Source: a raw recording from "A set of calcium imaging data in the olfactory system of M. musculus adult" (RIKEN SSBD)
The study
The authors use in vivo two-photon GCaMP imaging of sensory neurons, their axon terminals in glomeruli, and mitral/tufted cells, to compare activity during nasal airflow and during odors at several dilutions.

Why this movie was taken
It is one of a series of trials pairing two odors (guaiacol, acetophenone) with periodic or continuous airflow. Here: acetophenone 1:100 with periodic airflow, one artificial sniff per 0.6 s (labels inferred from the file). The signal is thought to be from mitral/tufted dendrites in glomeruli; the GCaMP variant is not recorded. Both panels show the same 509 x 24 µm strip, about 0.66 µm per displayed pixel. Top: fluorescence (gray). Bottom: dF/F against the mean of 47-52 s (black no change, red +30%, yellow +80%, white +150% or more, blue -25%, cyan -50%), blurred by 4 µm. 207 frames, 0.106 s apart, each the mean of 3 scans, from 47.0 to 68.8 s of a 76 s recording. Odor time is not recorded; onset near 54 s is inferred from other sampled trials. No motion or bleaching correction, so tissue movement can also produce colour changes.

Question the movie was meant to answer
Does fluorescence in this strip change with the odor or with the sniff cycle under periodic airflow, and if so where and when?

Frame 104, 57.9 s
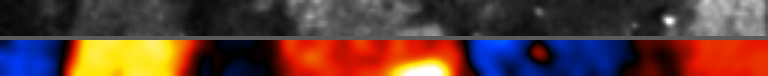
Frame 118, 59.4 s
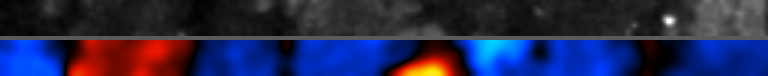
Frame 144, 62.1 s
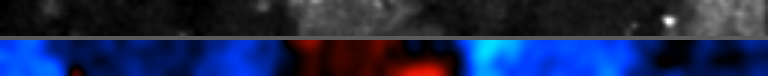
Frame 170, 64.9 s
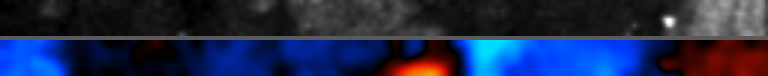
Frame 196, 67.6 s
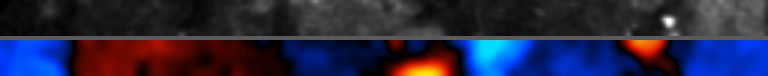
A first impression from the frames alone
Glomeruli strongly driven at odor onset sink below baseline and stay there to the end of the recording. Seen: both rise abruptly at 54.5-54.6 s, fall below their 47-52 s mean by about 57-57.5 s while other glomeruli still follow the odor, and stay low to 68.8 s (about -40% border, -26% far end). The border glomerulus also loses its pre-odor airflow rhythm. The deep border suppression keeps a sharp, fixed outline against the adjoining territory. The summary reports the same places in a repeat trial and not with guaiacol. Inference: sensory axons probably lose both tonic and airflow-driven glutamate release (adaptation or depolarization block), or slow presynaptic inhibition persists. Outlasting probable odor offset by about 8 s is long for fast inhibition.

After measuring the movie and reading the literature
Some odor-driven glomeruli stay dim after the odor
In one mouse's olfactory bulb, three of eight measured regions lit up at the start of a strong acetophenone odor, then dropped well below their resting level while the odor was still on and were still low about five seconds after its inferred end, in three of three acetophenone trials and none of three guaiacol trials.

What cannot be tested comes first. The movie shows mitral/tufted dendrites only, with one dilution per odor and inferred odor times. It cannot say whether sensory axons stop releasing transmitter or the bulb inhibits these glomeruli. The recordings appear to be one strip in one animal.

What is seen: 3 of 8 measured regions, A, E and F, rise at the start of acetophenone, then fall below baseline by 56.5-57.5 s while other regions pulse with the odor until about 60.5 s. At 62-66 s they are 54-75% below baseline in 3 of 3 acetophenone movies. Display handling changes these sizes (36-81% over the settings tried) but not the separation from B, D and G. In the two periodic movies the airflow rhythm falls in all three regions, for example in E from 7.8 to 0.5 and 10.0 to 0.2, with G nearly unchanged. It is reduced rather than abolished. F's rhythm partly returns after 65.4 s. The observation is therefore confirmed, with F added and 'to the end' limited to A and E in the periodic trials.

None of three guaiacol movies shows the deep drop, but milder ones occur: G falls 26-30% with less than half its rhythm in the two periodic ones. Motion, clipping and bleaching do not explain the result: the reference spot moves at most 0.13 um, neighbours keep their texture, and later trials do not start at the floor. E's own texture does change as it dims (r 0.19-0.41), and axial position was not measured. Averaging three scans cannot create a drop of many seconds.

F gives the best control. Guaiacol drives it to a similar peak and a larger sum, yet it returns to within 5% of baseline. In F, then, dendritic calcium or indicator load does not predict the drop. A second check went against a simple account: the small patch starts as early, responds more strongly and is not silenced; C and G do the same in one movie. Onset speed and size do not predict which region is silenced.

I infer failure of over-driven sensory neurons at about 65%, with inhibition in the bulb at 22%. The precedent is PMC11633753: the most sensitive glomerulus adapts below baseline at high concentration, as do its sensory axons, despite GABA-B/D2 block. PMC8059884 and PMC13066794 describe related suppression. What remains possibly new is the measured loss of airflow rhythm in 3 of 8 regions and the two-odor comparison in F. The source paper could not be read and may plot these trials. This is a clean, repeatable case of a known kind.

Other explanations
Inhibition within the bulb, pre- or postsynaptic (about 22%). For: glomerulus-sized outline; lesser dips elsewhere (B -24 to -27% late in guaiacol); would explain why onset size does not predict the drop. Against: lasts beyond 5-8 s; the closest paper excludes GABA-B/D2 for its adapting glomerulus; PMC8059884 reports MT suppression nearly always with reduced glutamate. Not tested here.
Receptor-level antagonism or residual odor (about 7%). Residual odor could lengthen the drop; pure antagonism does not fit the strong start.
Mitral/tufted intrinsic after-effect or indicator saturation (about 4%). Against: F with guaiacol. Tested only in F; A and E have no equal-sized guaiacol response.
Motion, focus or bleaching (about 2%). Against: stable bright spot and neighbours, odor specificity, E at 40-51 at the start of each acetophenone trial versus a floor near 12.5-12.8. For: low texture match in E; axial position was not measured.

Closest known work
Nearest: PMC11633753 (opened), Sci Adv 2024. Same: the most sensitive glomerulus in mouse mitral/tufted GCaMP imaging switches to rapid adaptation at high concentration, falls below baseline and rebounds after a delay that grows with stimulus strength; traced to transmission failure in sensory neurons (axon imaging, drugs, model). Differs: other odors (ethyl tiglate, hexyl acetate). Left as new here: measured loss of airflow rhythm in three regions under artificial sniffing, and one glomerulus compared with two odors; I did not see these in the passages I read.
PMC13066794 (opened): acetophenone among odors; responding glomeruli in Thy1-GCaMP6f mice are suppressed after odor, activity patterns persist for seconds. Population analysis; no sniff-rhythm analysis seen in passages read.
PMC8059884 (opened): glutamate and MT calcium adapt and suppress together.
PMC4585128 (opened): minutes-long peripheral habituation after 30 s odor, tested with later odor pulses.
PMC13116878 (abstract only): basal glomerular activity partly from endogenous and airflow-evoked sensory neuron spiking.

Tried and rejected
Rejected by my own check: that the first-activated or most strongly driven glomeruli are the ones silenced. Patch, B and, in 89, C and G break it. Column-wise correlation of onset with later level (rho -0.51, -0.36, -0.79) used non-independent columns and I do not rely on it.
Strict 'not with guaiacol': rejected in part. E is -8 to -19% and G -26 and -30% in the two periodic guaiacol movies, with G's rhythm reduced from 33 to 14 and 31 to 14.
Not unique to A, E and F: C is -27 to -29% with roughly halved rhythm (4.31 -> 2.03, 3.73 -> 1.47) in 92 and 91, and B, C, D and G dip at 60.7-61.5 s.
Drift, saturation, clipping at zero and repeated frames do not explain the result. Projection or averaging: each frame averages 3 scans and the color panel is blurred by 4 um; neither can make a drop lasting many seconds, and I measured the gray panel. It is only lightly smoothed, but no raw data or other depths were available. The excerpt ends at 68.8 s, so recovery of A and E within the trial cannot be seen. Trial order and interval are not recorded.

